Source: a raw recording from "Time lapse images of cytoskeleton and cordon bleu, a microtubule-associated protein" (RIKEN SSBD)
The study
The authors ask how microtubules affect condensate formation and actin assembly by the actin nucleator Cobl (cordon-bleu) at epithelial junctions. They combine recordings of cells with cell-free assays of purified proteins.

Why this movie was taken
It is a no-Cobl condition in a set of TIRF actin polymerization assays that also includes actin alone and actin with 100 nM Cobl plus microtubules. There are no cells. Actin monomers (1 µM rabbit skeletal muscle actin, 20% Alexa Fluor 488-labelled, grey) are mixed into polymerization buffer with 8 µM taxol-stabilized microtubules; concentrations are from the general protocol. Only actin is imaged, so microtubules cannot be seen. The glass carries inactivated (NEM) myosin to tether filaments; the buffer has 0.5% methylcellulose; room temperature. TIRF shows only what lies close to the glass. One panel, 0.16 µm per pixel, field 82 µm, 91 frames. Timing is uncertain: 10 s per frame in the archive (15 min), 5 s in the file header (7.5 min). The delay from mixing to the first frame is unknown. Lightly smoothed, fixed contrast, no bleach or drift correction; brightness is not comparable with other movies.

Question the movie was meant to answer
How does actin assemble over time when microtubules are present but Cobl is not?

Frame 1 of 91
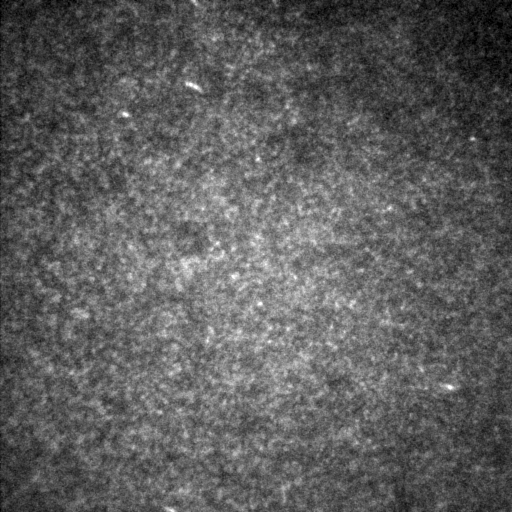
This is a cell-free system in which purified actin must start filaments by itself. Two or three ATP-actin monomers form an unstable nucleus that usually falls apart; a nucleus that survives elongates, mainly at its barbed end. From other work, nucleation is the slow step, and at 1 µM actin, well above the barbed-end critical concentration of about 0.1 µM, each filament should gain roughly 10 subunits, or nearly 30 nm, per second [PMC10216264 cites 10 subunits/s for a similar concentration]. Cobl would normally help by gathering monomers into nuclei, but it is absent. The unlabelled, taxol-stabilized microtubules test whether a microtubule lattice alone promotes nucleation or guides and bundles actin. Inactivated myosin and methylcellulose hold filaments near the glass, where TIRF detects them.

Very little filamentous actin lies near the glass: only a handful of short filaments or bright spots stand out across 82 µm. Freely diffusing labelled monomer would give a smooth glow, so the mottled grain of the haze is more probably labelled actin, or other fluorescence, stuck to the glass. The clearest filament is about 3 µm long, roughly 1,000 subunits. At the expected rate it needed some 100 s to grow, so it probably began before recording, unless it was carried over as a preformed fragment. The compact spots could be very short filaments or aggregates. Nothing yet reveals microtubule-templated actin; the coming frames can separate new nucleation from elongation.

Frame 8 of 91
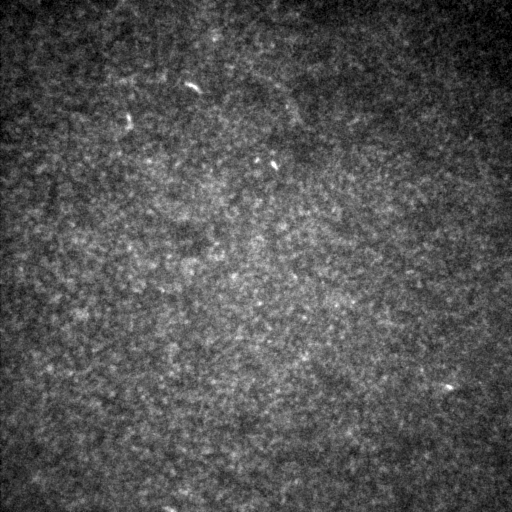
Actin is still in its slow phase: nucleation is rare, and the filaments present show no clear net growth. The longest clear filament remains about 3 µm long, although 35-70 s at the expected rate should have added 1-2 µm. It alternates between bent and straighter shapes, so it is probably held at only part of its length and flexing thermally. Its barbed end may be blocked, assembly-competent monomer may be scarcer than the nominal 1 µM, or the growing end may lie beyond TIRF range. This weakens the earlier growth-based estimate of its age and makes a preformed fragment more plausible.

A compact spot became a filament about 2.5 µm long within one frame, then stayed similar. That is far too fast for polymerization, so an existing filament probably settled or swung toward the glass. A roughly 1.5 µm filament appearing abruptly in the current frame probably also landed from solution. No aligned actin tracks reveal microtubule-guided assembly.

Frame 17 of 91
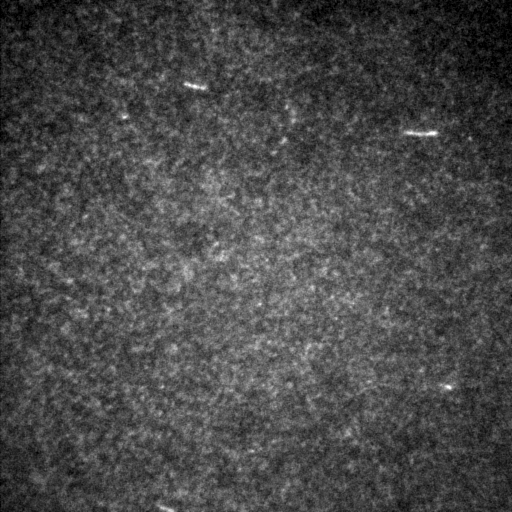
Actin filaments are being exchanged between solution and the glass, with no net gain in filament number: nucleation near the surface is still rare. A filament about 5-6 µm long (roughly 2,000 subunits) comes into range within 10-20 s, when growth could add only about 0.6 µm, so it must have formed elsewhere. It rotates, shifts several micrometres and varies between about 6, 3.5 and 5.5 µm in visible length, probably because it is loosely held by crowding methylcellulose and parts of it lift out of TIRF range. That mobility argues against attachment to a fixed microtubule, although a drifting one remains possible.

Other filaments behave similarly. A short one pivots in place, then collapses to a spot, consistent with tethering at one end and tilting away, while others vanish between frames. The longest filament of the earlier frames reads 3.5-3.7 µm, but its visible length had fluctuated to that value early on, so sustained elongation is not established.

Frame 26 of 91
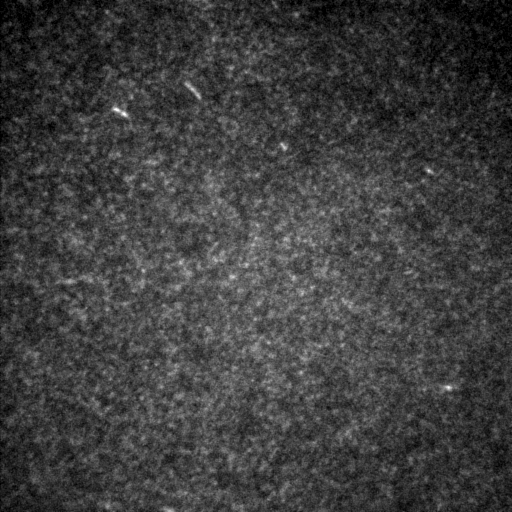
The actin population is still being reshuffled at the glass rather than growing. One filament now shows how it is held: one end stays put while the rest swings through at least 45°, in both directions, so a single point of contact, probably NEM-myosin, anchors it. This refines the earlier idea of partial tethering and argues against binding along a fixed microtubule. When lying flat it still measures about 3.5 µm, although 45-90 s at the expected rate should have added 1.3-2.7 µm, so its elongation is slow or blocked, perhaps by scarce competent monomer or a capped or anchored barbed end.

The short filament that had collapsed to a spot is back at about 2.5 µm within 10-20 s and then keeps that length, which supports tilting out of TIRF range rather than depolymerization. The 5-6 µm filament is lost from view, and others visit for only a frame or two. A new spot persists, but a landed fragment explains it as well as nucleation does.

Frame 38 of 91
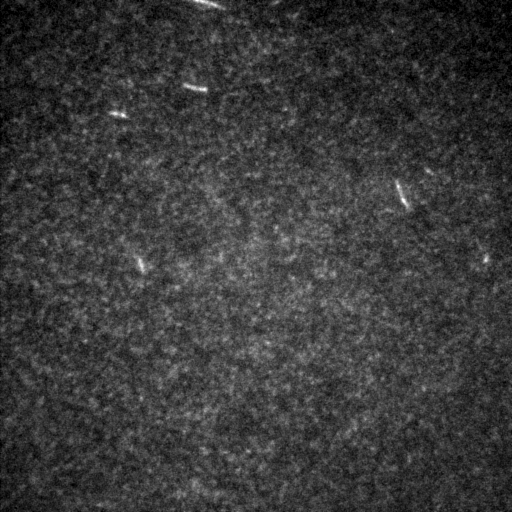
Actin is still joining the surface mainly by capture of ready-made filaments. A filament appears midway through the interval at about 2.5 µm, turns steeply and reaches about 5 µm within 20-40 s. Growth could supply only about 0.5-1.1 µm of that, so it probably settled progressively into TIRF range. Another of at least 5 µm enters at the field edge, and a third, about 2.5 µm long, arrives already formed and then rotates. Others have left, so the rise in visible filaments is slight. The longer arrivals could mean that polymer is lengthening in solution, but two are too few to show it.

The end-anchored filament keeps swinging: it rests near one orientation in most frames but tips about 50° away and back between single frames, so its free part stays mobile and is not held along a fixed track. Lying flat it now reads about 3.7 µm, some 0.7-1 µm more than at its longest early on, against 5-10 µm expected since recording began. Elongation is therefore at most about a fifth of the expected rate, but not clearly zero, which fits a barbed end that is often blocked or starved of competent monomer. The persistent spot, now a dim stub, has not clearly lengthened, which weakens the idea that it is a growing nucleus. No aligned tracks suggest microtubule guidance.

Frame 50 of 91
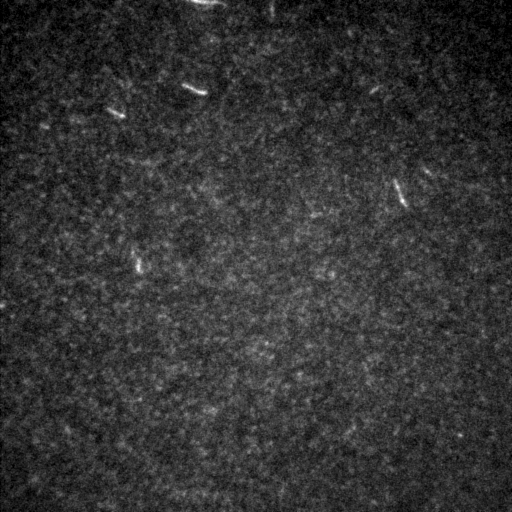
Actin filaments stay anchored but lengthen too slowly to show within this interval, so the system remains limited by scarce nucleation and very slow growth. The 3.7 µm filament now reads about 3.9 µm and the roughly 5 µm one about 4.8 µm, within their flicker, although 60-120 s at the expected rate should have added 1.6-3.5 µm to each.

The short filament known from earlier frames, now about 3 rather than 2.5 µm, swings its free end through some 55° and back while its opposite end stays put, a second case of single-point tethering, probably by NEM-myosin. A short filament briefly touches it in a branch-like shape and one lies alongside soon after, but neither stays, so this looks like chance contact from solution, not branching or bundling. A new spot persists without lengthening.

A very faint, stationary streak hints at something less mobile. It could be actin held just above the glass or weakly bound to an unseen microtubule, but it is too dim to establish guidance.

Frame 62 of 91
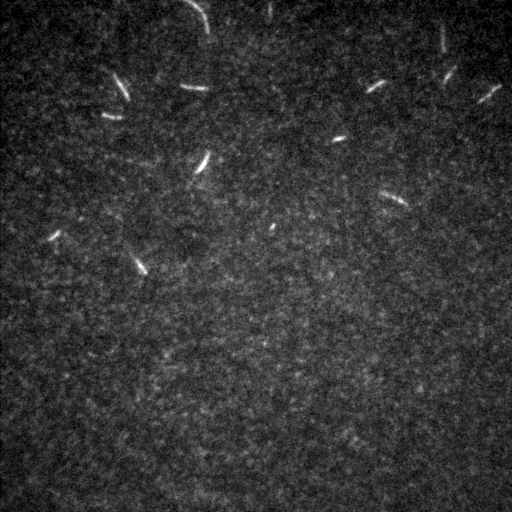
The glass now holds roughly twice as many actin filaments, about 15 against 7 or 8, but most arrived ready-made. Numbers were flat or falling until midway through the interval, then filaments of 2.5-5.5 µm appeared within 10-20 s, when growth could add at most about 0.6 µm. Polymer formed in solution is probably settling under methylcellulose crowding. Filaments already tethered keep the same brightness before and after the rise, so a shift of focus does not account for it; nearly all the new filaments fall in one half of the field.

The roughly 4.8 µm filament swings about 40° around a fixed end and reads 5 µm, so it too is single-point tethered and barely grows. The one first seen at 3 µm now reads 4.3-4.6 µm; successive notes suggest creeping elongation, at most about a fifth of the expected rate, rather than a complete block.

The faint streak stays put, straight and about 8 µm long, but new filaments lie at varied angles and do not align with it, giving no support for microtubule guidance.

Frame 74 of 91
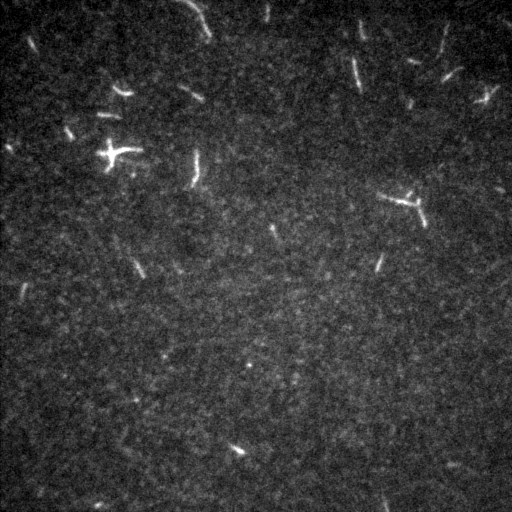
Actin capture at the glass is accelerating, and filaments are now gathering on one another. About 15 filaments become 25-30, a few of them in the formerly empty half; most still enter ready-made at 2-5 µm. This suggests growing polymer stock in solution.

At one site a single filament of about 4 µm is joined by a second within 10-20 s, and the pair opens into a V and closes into a bright, compact bundle. A further filament about 8 µm long then settles beside them within 10-20 s, far too fast to have grown there, and the pair swings across it to make a cross of about four arms. With no branching factor present, crowding by methylcellulose or a clump of NEM-myosin probably holds them. The faint streak lies beside this site, so a microtubule contact cannot be excluded, but the arms do not follow it.

Elongation remains slow: one flat, steadily oriented filament goes from 3.3 to about 3.8 µm, against 1.8-3.6 µm expected gain. A persistent spot becomes 2 µm long within 10-20 s, then stops; it had briefly shown that length before, fitting a tilted filament settling rather than a growing nucleus.

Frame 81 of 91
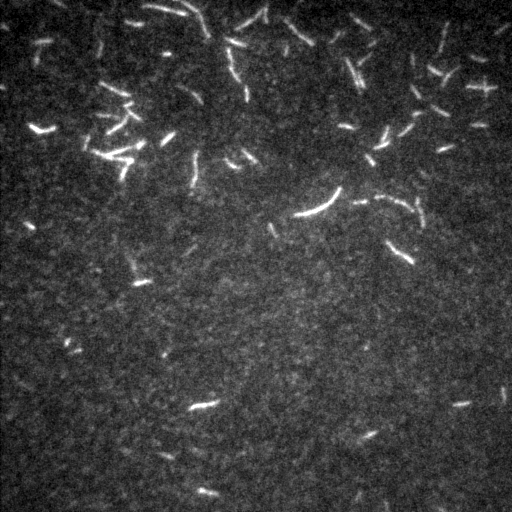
Actin capture has sped up sharply: visible filaments more than double, from 25-30 to about 60-70, and again most enter already 2-4 µm long. Polymer is probably still building up in solution and landing faster than it leaves. Filaments already at the glass barely lengthen; one held flat stays near 6 µm, although 1-2 µm of growth was expected.

Filaments also reach the sparse half, bright and sharp, but most shift or vanish between frames: about four tenths of the filament signal there is still in place one frame later, against seven tenths in the crowded half. Detection alone therefore cannot explain the difference; fewer active NEM-myosin tethers there may.

The four-armed cluster closes into a bright bar about 8-9 µm long, then splays into a zigzag, so its contacts are loose and reversible, as crowding would produce. A bright filament goes from about 5.5 to 9 µm within one frame, too fast for monomer addition. It is no dimmer per unit length afterwards, so overlapped filaments did not simply slide apart; the rest of the filament probably settled into range, or another annealed to its end. The varied orientations still show no microtubule guidance.

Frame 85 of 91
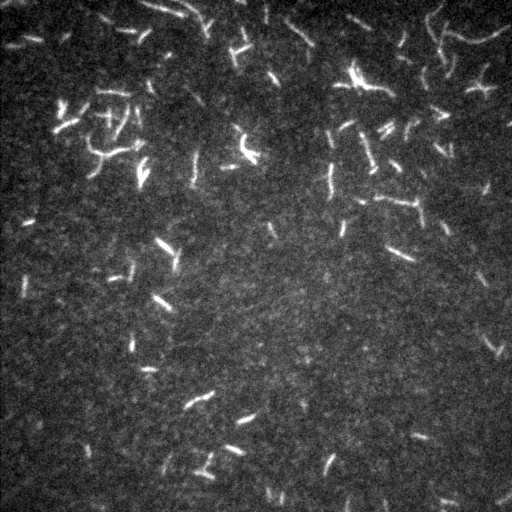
Actin capture comes in a burst and then pauses: visible filaments rise by about a third, to roughly 80-90, almost all in the first half of the interval, and about double in the sparse half. Turnover there remains high, with around half of the filament signal gone from its place one frame later, which still fits weak tethering.

A thin, flexible filament about 11 µm long comes into range within 5-10 s. At about 4,000 subunits it would need some 400 s at the expected rate, so growth in solution during this experiment is plausible, as is annealing. At the glass, by contrast, filaments of about 6 µm lying flat gain nothing measurable, against 0.5-1.1 µm expected.

Contacts between filaments are multiplying but stay loose. A new multi-armed cluster assembles, the zigzag opens into separate curved arms, and a bright wedge splits into two filaments. The bright 9 µm filament bends sharply, then swings and shows only about 6 µm. It dims only slightly, which suggests that part of it has lifted out of TIRF range rather than that two overlapped filaments have parted. Crowding or shared tethers could explain the contacts; the varied angles still give no sign of microtubule guidance.

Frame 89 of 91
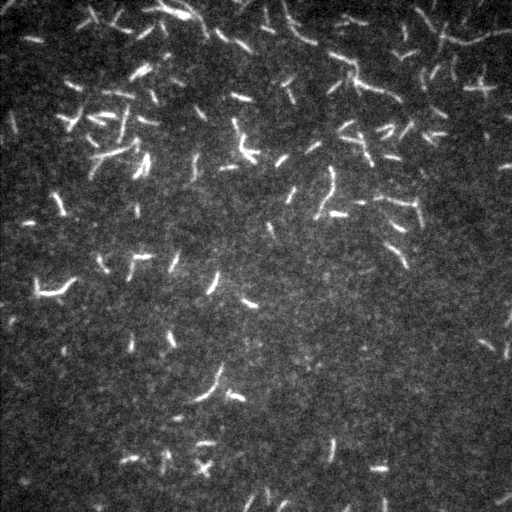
Actin filaments are still accumulating at the glass with no sign of slowing: visible filaments rise by about a third again, to roughly 105. Both halves gain. In the sparse half arrivals outnumber losses, although turnover there stays higher than in the crowded half, as weak tethering would produce.

Surface-held filaments still show no steady elongation: the 7 µm arm of a stable L-shaped pair keeps its length, although 0.5-1.1 µm of growth was expected. The filament that had shrunk from about 9 to 6 µm in view is back to about 9 µm within 5-10 s and then mostly stays there, at nearly unchanged brightness, so its missing stretch probably settled back into range.

The contacts remain loose. A bright multi-armed cluster unfolds into a bent chain about 16 µm long, a side-by-side pair repeatedly opens and closes, and one curved structure appears to lose an arm. Such exchange favours overlapping filaments held by crowding over true branches or stable bundles. Orientations stay varied, so microtubules still show no sign of guiding actin; whether they affect nucleation needs the actin-alone control.

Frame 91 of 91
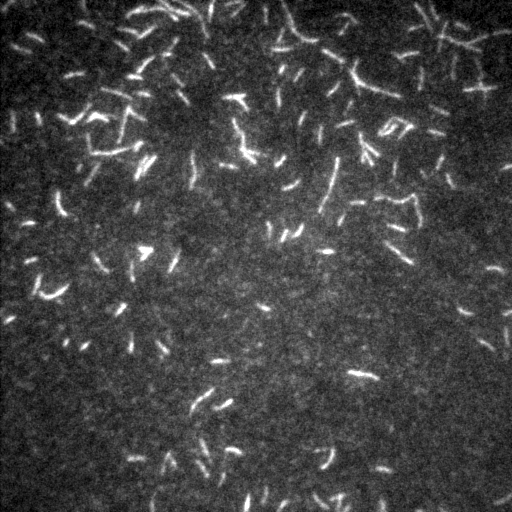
Actin is still accumulating at the glass as the recording ends, from about 105 visible filaments to roughly 120, with no plateau. The sparse half gains most of them, though it still holds fewer than half as many as the crowded half. Arrivals remain ready-made: one filament about 5 µm long appears within 5-10 s, when growth could add at most about 0.3 µm.

Contacts keep dissolving. The 16 µm chain separates into two filaments, a U-shaped structure sheds its short arm and a small cross falls apart, supporting overlap rather than branching, while other filaments gather into new fans and triangles. A bent filament straightens but keeps a contour of about 9 µm, showing flexing; 10-20 s is too short to judge its growth.

Overall, without Cobl, actin with microtubules stays sparse for most of the recording, then accumulates late, probably from slow nucleation in solution followed by capture. Microtubule guidance never became evident; any effect on nucleation requires the actin-alone comparison.

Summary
Purified actin has to start its own filaments here: small nuclei form rarely, and survivors elongate mainly at the barbed end. Methylcellulose then crowds filaments toward the glass, where NEM-myosin probably tethers them. For the first half, until about frame 50 (490 s at 10 s per frame, 245 s at 5 s), only a handful of filaments are visible. They land, leave or swing about one fixed end. About 15 are present at frame 62 (610 or 305 s), 25-30 at frame 74 (730 or 365 s), 60-70 at frame 81 (800 or 400 s) and about 120 at frame 91 (900 or 450 s), with no plateau. Most arrive already 2-5 µm long, too fast for local growth, so they probably formed in solution. Filaments held at the glass creep: the best-followed one gains only about 1-1.5 µm in 60 frames, roughly 2-4 nm/s against the nearly 30 nm/s expected. Late filaments overlap in loose clusters that repeatedly open and re-form.

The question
Largely answered for this condition. With microtubules but no Cobl, actin still assembles: visible filaments stay sparse through frame 50, then rise steeply from frame 62 to 91. They remain mostly individual, short and variously oriented, with reversible contacts instead of lasting bundles (frames 81-91). No straight, aligned tracks suggest microtubule guidance, but microtubules are unlabelled, so weak or brief contact cannot be excluded. In another purified system actin and microtubules likewise assembled independently until the linker tau was added (PMC4421749).

The companion movies give no sign that microtubules alone speed assembly. Two actin-alone movies show about 70 filaments at frame 62 and 135-140 at frame 91; the two other microtubule replicates show about 70-75 and 95-115. One Cobl-plus-microtubule movie is well ahead, with about 40 at frame 31 (4-19 in the movies without Cobl) and 150 at frame 62. This replicate is the laggard at frame 62 but catches up by the end. Its uncertain frame interval and the unknown mixing delay prevent an absolute lag time, and with two or three movies per condition small effects would be missed. The rise measures capture at the glass as well as polymerization, so it does not give a nucleation rate.

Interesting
1. Surface filaments hardly grow while ready-made ones keep arriving. Long-lived filaments in the actin-alone movies also lengthen only by a few nm/s, so microtubules are probably not the cause. Crowding alone is an unlikely brake, since actin grew at about 30 nm/s in 0.3% methylcellulose with profilin (PMC4421749) and PEG sped elongation (PMC10216264). Tethering might impede barbed ends, or competent monomer may be scarce. The slow growth is fairly certain; the cause is not. Adding fresh, differently labelled monomer and varying NEM-myosin density would separate these.

2. Visible number rises eight- to ninefold from frame 62 to 91, whereas steady nucleation with constant capture should give a roughly linear rise. Filaments might be captured efficiently only once long enough, or fragmentation might add new ends. Tethered filaments do not brighten as the rise begins, so focus is an unlikely cause, but confidence stays low because the other replicates rise earlier and more gradually. Bulk pyrene assays alongside TIRF, and seeds of known length at several methylcellulose concentrations, would test this.

3. One half of the field holds more filaments, more stably (about 85 against 38 at the end), while the other has high turnover. The other movies fill both halves about evenly, so this is probably a fault of this chamber, not a property of actin with microtubules. Filaments in both halves are equally sharp and bright, so uneven tethers are more likely than uneven focus. Labelling myosin, or landing preformed filaments on the same glass, would test this. Labelling microtubules would also show whether they lie unevenly.

